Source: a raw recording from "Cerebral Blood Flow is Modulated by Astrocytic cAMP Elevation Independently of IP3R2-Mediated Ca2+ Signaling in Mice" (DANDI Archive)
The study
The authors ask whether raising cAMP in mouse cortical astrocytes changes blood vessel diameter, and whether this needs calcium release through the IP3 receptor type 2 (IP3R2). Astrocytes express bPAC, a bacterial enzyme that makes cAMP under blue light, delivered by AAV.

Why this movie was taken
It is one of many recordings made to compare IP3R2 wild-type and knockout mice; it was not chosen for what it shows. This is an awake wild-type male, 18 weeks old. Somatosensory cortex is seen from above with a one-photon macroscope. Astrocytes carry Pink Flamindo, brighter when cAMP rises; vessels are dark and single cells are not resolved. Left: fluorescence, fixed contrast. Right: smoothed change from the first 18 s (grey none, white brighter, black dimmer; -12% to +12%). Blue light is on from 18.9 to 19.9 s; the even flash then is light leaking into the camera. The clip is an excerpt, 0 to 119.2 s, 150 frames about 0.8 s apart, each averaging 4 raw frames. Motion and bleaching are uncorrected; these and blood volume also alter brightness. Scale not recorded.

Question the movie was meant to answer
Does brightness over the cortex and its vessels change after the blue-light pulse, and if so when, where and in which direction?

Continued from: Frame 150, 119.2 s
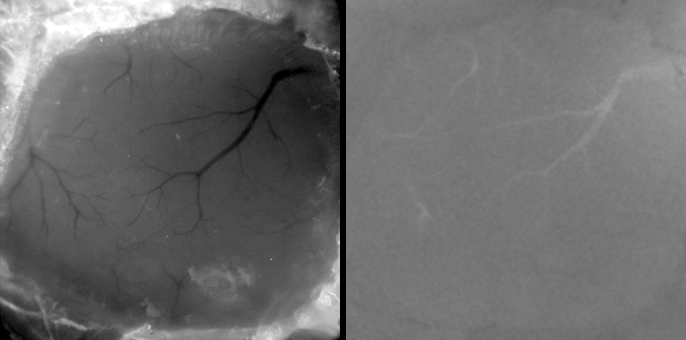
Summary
Cortical astrocytes make cAMP through bPAC and clear it through phosphodiesterases, while nearby vessels carry haemoglobin that absorbs light. Before the pulse the parenchyma stayed near baseline, although the vessels brightened briefly around 8 s and darkened slightly by 18.4 s. Light leak hid the start of the response at 19.2 to 20.0 s. By 21.6 s, with the light off, Pink Flamindo was about 12% brighter left of and below the trunk's fork and about 6% brighter in the upper cortex. It held near this level to about 32 s, fell slowly to 45 s and faster afterwards, reached half its height between about 50 and 62 s depending on place, and was almost gone by 80 to 88 s. This fits cAMP production outlasting the light, then phosphodiesterases overtaking decaying bPAC. A drop of 1 to 2%, shared with the bone, accounts for part of the fall around 50 to 56 s and for the final level below baseline. Vessels swung between darker and lighter every few seconds throughout, mostly while the window was still, as in vasomotion. Wide lightening near 8, 37, 48, 93 and 118 s came with slight shifts of the whole window, so with movement of the mouse, and usually outlasted them.

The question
The movie answers partly. Cortical brightness clearly rises after the pulse: it is visible at 20.8 s, strongest left of and below the trunk's fork, still about 8% there at 51.2 s and about 1% at 71.2 s. An astrocyte cAMP rise is the likeliest cause. The lasting plateau while the bone falls back is the main evidence against leak. In cultured cells blue light alone hardly brightened Pink Flamindo (PMC5544736). Less microvessel blood could also brighten tissue, and no bPAC-free control is shown. Vessels change in both directions: they darken most at 22.4 to 23.2 s, but swings precede the pulse and continue throughout. The lower trunk is at most 2 to 3% wider for about 10 to 20 s; the left tree's main stem and the upper vessel show no widening above about 1%. The one sustained change is local: a lower branch of the left tree narrows from about 35 s, reaching 8 to 9% by about 100 s. One wild-type recording cannot test IP3R2; two other wild-type recordings and one knockout recording from the dataset also brighten and fade.

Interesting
1. A one-second pulse gives a rise with a half-life of about 40 s, somewhat longer where it was strongest. bPAC activity itself decays with a time constant near 10 s in other work (PMC8522238), so limited phosphodiesterase capacity or slow sensor unbinding may add to it. I am fairly sure of the duration, not the cause. Test with graded light, phosphodiesterase inhibitors, a bPAC-free control, and local decay rates compared with expression maps.

2. The vessel tree lightens just after slight shifts of the whole window, before and after the pulse, often starting at the trunk's exit. In other work, large draining veins lose haemoglobin at locomotion onset (PMC11931294), so the trunk may be doing the same. I am fairly sure these episodes are spontaneous, moderately sure they are blood loss. Test with pupil and locomotion tracking, artery-vein identification and haemoglobin-sensitive reflectance. Between episodes the left tree tends to swing up to a second before the trunk, the order expected if vasomotion starts in arteries and reaches veins (PMC12361817).

3. A lower branch of the left tree becomes lighter and narrower from about 35 to 45 s and stays so. This could be slow constriction, perhaps under endfoot control, or a local focus change. Another recording of the same mouse shows only 3 to 4% narrowing there, late. I am fairly sure of the narrowing in the image, unsure that it is constriction or due to bPAC. Test with two-photon diameter measurements of labelled plasma and repeated trials without light.

